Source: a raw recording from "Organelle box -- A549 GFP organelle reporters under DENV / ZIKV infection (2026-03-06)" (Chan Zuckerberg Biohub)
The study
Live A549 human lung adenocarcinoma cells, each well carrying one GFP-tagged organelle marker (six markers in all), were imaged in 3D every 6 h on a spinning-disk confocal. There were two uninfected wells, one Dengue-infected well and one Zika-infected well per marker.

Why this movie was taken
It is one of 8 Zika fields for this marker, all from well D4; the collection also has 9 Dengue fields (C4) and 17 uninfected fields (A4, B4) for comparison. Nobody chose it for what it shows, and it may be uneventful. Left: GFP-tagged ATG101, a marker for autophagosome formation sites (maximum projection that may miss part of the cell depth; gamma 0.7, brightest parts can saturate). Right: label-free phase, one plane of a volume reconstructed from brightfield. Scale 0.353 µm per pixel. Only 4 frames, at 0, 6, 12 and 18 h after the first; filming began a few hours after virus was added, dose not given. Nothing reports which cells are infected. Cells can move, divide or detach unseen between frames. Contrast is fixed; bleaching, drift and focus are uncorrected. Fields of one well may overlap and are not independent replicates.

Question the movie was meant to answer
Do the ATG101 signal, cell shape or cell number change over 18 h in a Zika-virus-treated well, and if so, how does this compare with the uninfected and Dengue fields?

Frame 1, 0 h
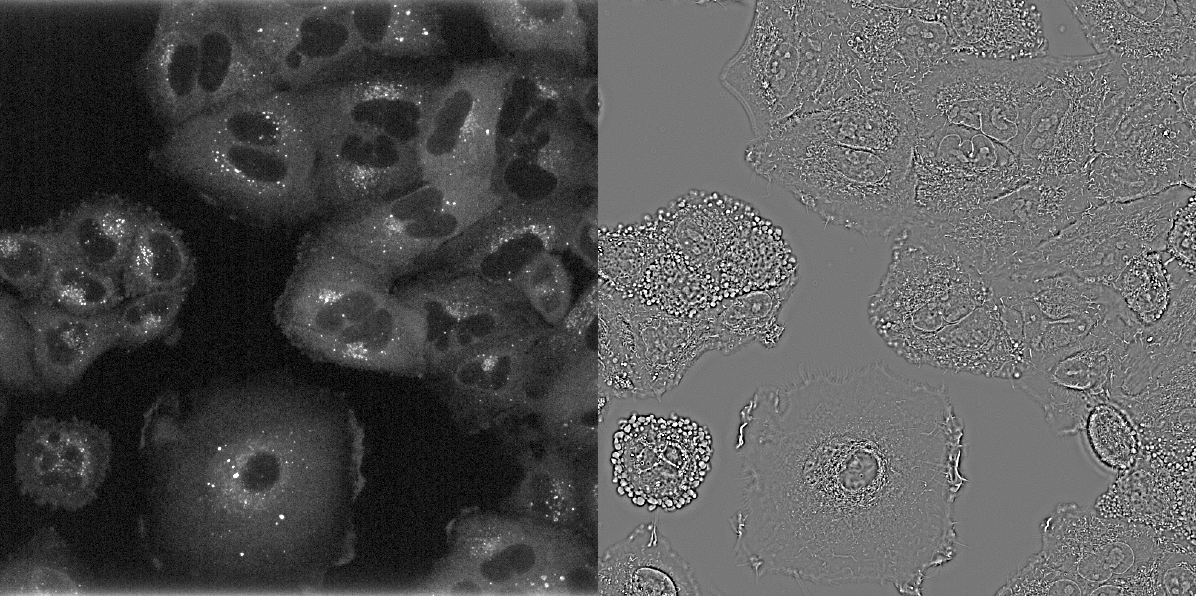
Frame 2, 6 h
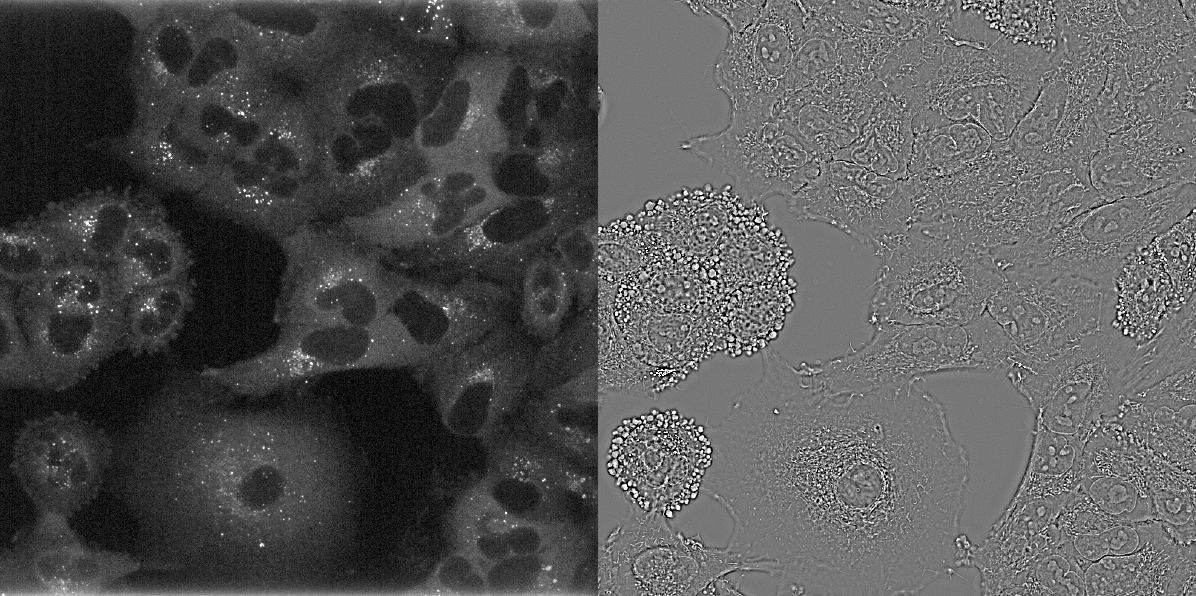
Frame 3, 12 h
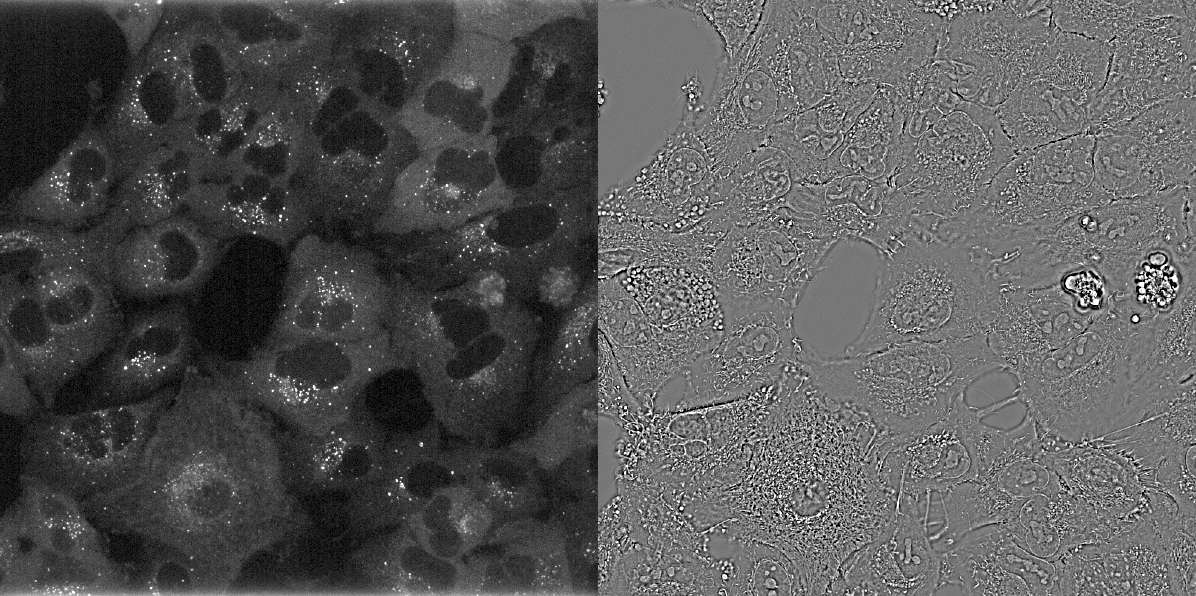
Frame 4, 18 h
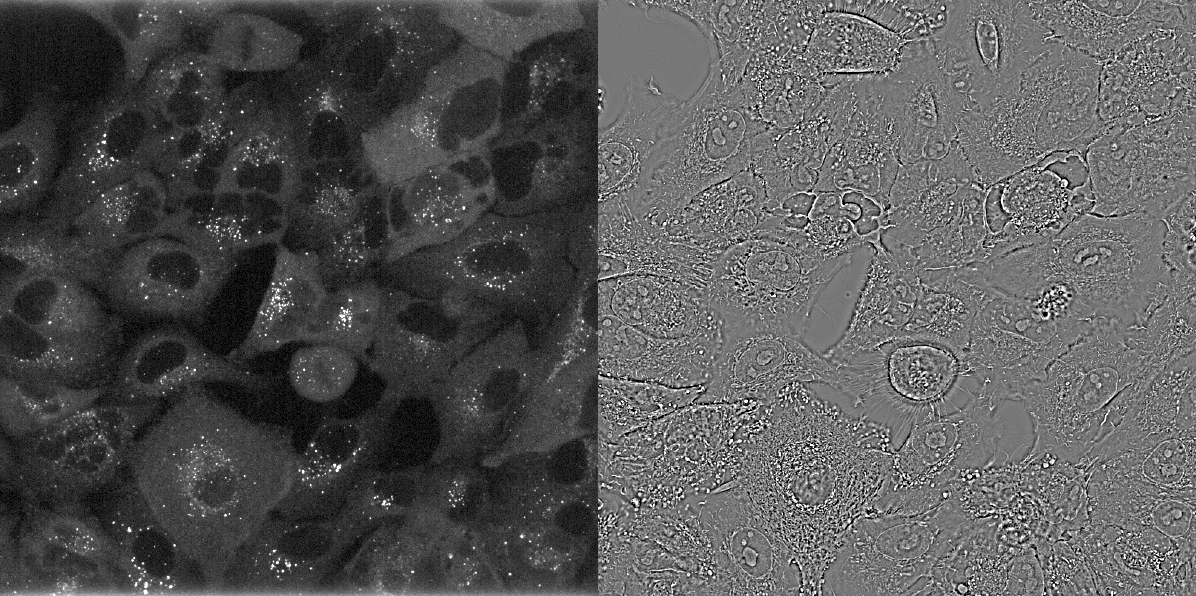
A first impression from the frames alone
The sharp-edged lobes at 18 h appear in a cell that already held several ATG101-poor compartments, so lobed nucleus, vacuoles and pockets must be separated. At 6 and 12 h a cell here shows several rounded ATG101-excluding bodies that look like a multilobed or fragmented nucleus, with a puncta cluster beside them. At 18 h a row of dark lobes lies in nearly the same place beside a similar cluster, and the phase image now shows sharply bounded clear lobes there that were not obvious earlier. Identity across 6 h gaps is probable, not certain. Readings include ER-derived vacuoles (reported for Zika in other cell types), an increasingly lobed or micronucleated nucleus, fluid-filled blebs, or pockets between cells. If the lobes grew inside a cell with an abnormal nucleus, both might share a cause, such as a failed division. A link to Zika is a guess.

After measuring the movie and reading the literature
Clear fluid pockets beside a cell's lobed nucleus
In one Zika-treated field, a cell with an ordinary lobed nucleus, and a second cell nearby, gained sharp-edged, clear, fluid-like pockets by 18 hours that do not look like nucleus, but whether the virus or simple crowding is responsible is unknown.

What cannot be tested comes first. Nothing marks infection, DNA, ER or membrane; there is no z-stack; there is one Zika well. The claim kept is narrow: in this field, 2 cells gained bold-edged, mostly empty bodies between 12 and 18 h, and these look like fluid spaces rather than more nucleus.

The reader was right that successive ATG101-poor bodies must be separated. At 0 h the site holds two smooth nuclei side by side. At 6 and 12 h there are two apposed lobed nuclei with thin outlines, nucleolus-like contents and puncta on their outer sides. A division before 6 h is possible but was not filmed. At 18 h a nuclear-looking body remains, flanked by new bold-edged lobes beside the puncta cluster. Boundary phase SD is 54-59, against 36-42 for this cell's lobes earlier.

Measurements against this also exist. The middle nuclear-looking body scores 54 because it shares edges. Lobe GFP (10-11) is below this cell's nuclear body (14.5) but close to another nucleus (11.35). The ZIKV_5 pocket equals a nearby dark nucleus (10.9). GFP therefore does not settle those cases.

The second cell is clearer. Its pockets have half the GFP of its own nucleus. A rim of grey 58-70, against 26-38 beyond, borders the crescent in 7 of 7 directions facing the darker neighbour. This favours a space within the cell, though a process of its bright upper neighbour could mimic it. In the main cell the rim test is uninformative, and the lobes touch the junction, so trapped medium remains a live rival. Maximum projection hides any roof or floor and narrow-gap haze mimics thin cytoplasm; projection could therefore make a pocket look enclosed, but it cannot make the phase outlines, which come from a single plane.

Pockets recur in ZIKV_5 (2 candidate cells), ambiguously in ZIKV_8, and in 0 of 3 Dengue or uninfected movies. However, the two positive fields are also the most crowded at 18 h: about 5% open medium, against 12-25% elsewhere. Crowding explains the pattern as well as Zika does, and only 5 of 33 other fields were seen. Lobed nuclei occur in the controls, so a shared failed-division cause is not supported.

The nearest opened paper, PMC9555206, shows vacuoles in Zika-infected neural progenitors and cites ER vacuolization in HeLa cells, fibroblasts and astrocytes. PMC9431523 reports A549 rounding from about 24 h. What would be new is at most an early live A549 example. Mechanism, ER origin and virus dependence are untested.

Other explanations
(a) Medium trapped between a retracting cell and its neighbours, about 33%. For: main-cell lobes abut the junction; narrow medium gaps read grey 21-28 from haze, like those lobes; the ZIKV_5 pocket lies along a beaded edge with a bright neighbour on its right; positive fields are the most crowded. Against: the rim in cell 2, although a thin process of its bright upper neighbour could mimic it. (b) All lobes nuclear or micronuclei, about 8%. For: GFP in the main lobes (10-11) is close to some nuclei (11.35), and the ZIKV_5 pocket (10.9) equals a neighbouring dark nucleus (10.9). Against: empty interiors, a separate nuclear body, cell 2's GFP. (c) Fluid-filled blebs, about 4%: the outlines lie within the sheet and are concave against the core. (d) Cell-in-cell, possible for cell 2 and more so for the rounded ZIKV_5 cell at (134,150); against in cell 2: only one nucleus seen and one cell there at 12 h. (e) Shared cause by failed division: not supported; lobed nuclei occur in control fields without pockets, and no mitosis was filmed. (f) Focus or display artefact: unlikely, neighbours unchanged.

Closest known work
Nearest opened: PMC9555206 (passages): vacuoles by EM in Zika-infected neural progenitors, more at 72 h; it states that ER vacuolization and paraptosis-like death were reported in infected HeLa cells, fibroblasts and astrocytes. Same: vacuoles in a Zika culture. Differs: infection and membranes shown there, not here; cell type; time. PMC5470047 (Monel 2017), the original, could not be opened. PMC7508361 (opened passages): vacuolization and nuclear alterations in infected myoblasts at 48 h. PMC6971992 (opened passages): review of ER-derived vacuoles with Zika. PMC9431523 (opened passages): Zika-infected A549 round up and impedance falls from about 24 h; the returned passages mention no vacuoles. PMC5303270 (opened passages): extra centriolar foci with Zika and Dengue, multipolar spindles with Zika; differs because controls here have lobed nuclei too. PMC13288479 (opened): Zika aggresomes in A549; no match for vacuoles or lobed nuclei. PMC10014542 (abstract opening only): A549 vacuolization without virus. Left as new: at most a live, label-free A549 example at under about a day, if the pockets are intracellular and viral, neither of which is shown.

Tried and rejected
Counting bold-edged bodies by edge strength alone was not specific: granular edges and junctions score as high (uninfected1_8 reaches 65). It found all five main large bodies in the two known cells, so it was used to nominate candidates, then shuffled galleries were scored by eye after the main examples had been seen (not truly blind). All 81 strong and 126 weaker candidates were viewed; the last 30 added no clear case; one (98, ZIKV_8) is part of the already ambiguous cell. GFP level as a test of vacuole against open pocket was rejected for the main cell (haze), and GFP as a test against nucleus was rejected for the main cell and ZIKV_5. The rim test was uninformative in the main cell. A Zika-specific claim was narrowed because crowding tracks the positive fields. No frequency statistics: one Zika well, and only 5 of 33 other fields seen.

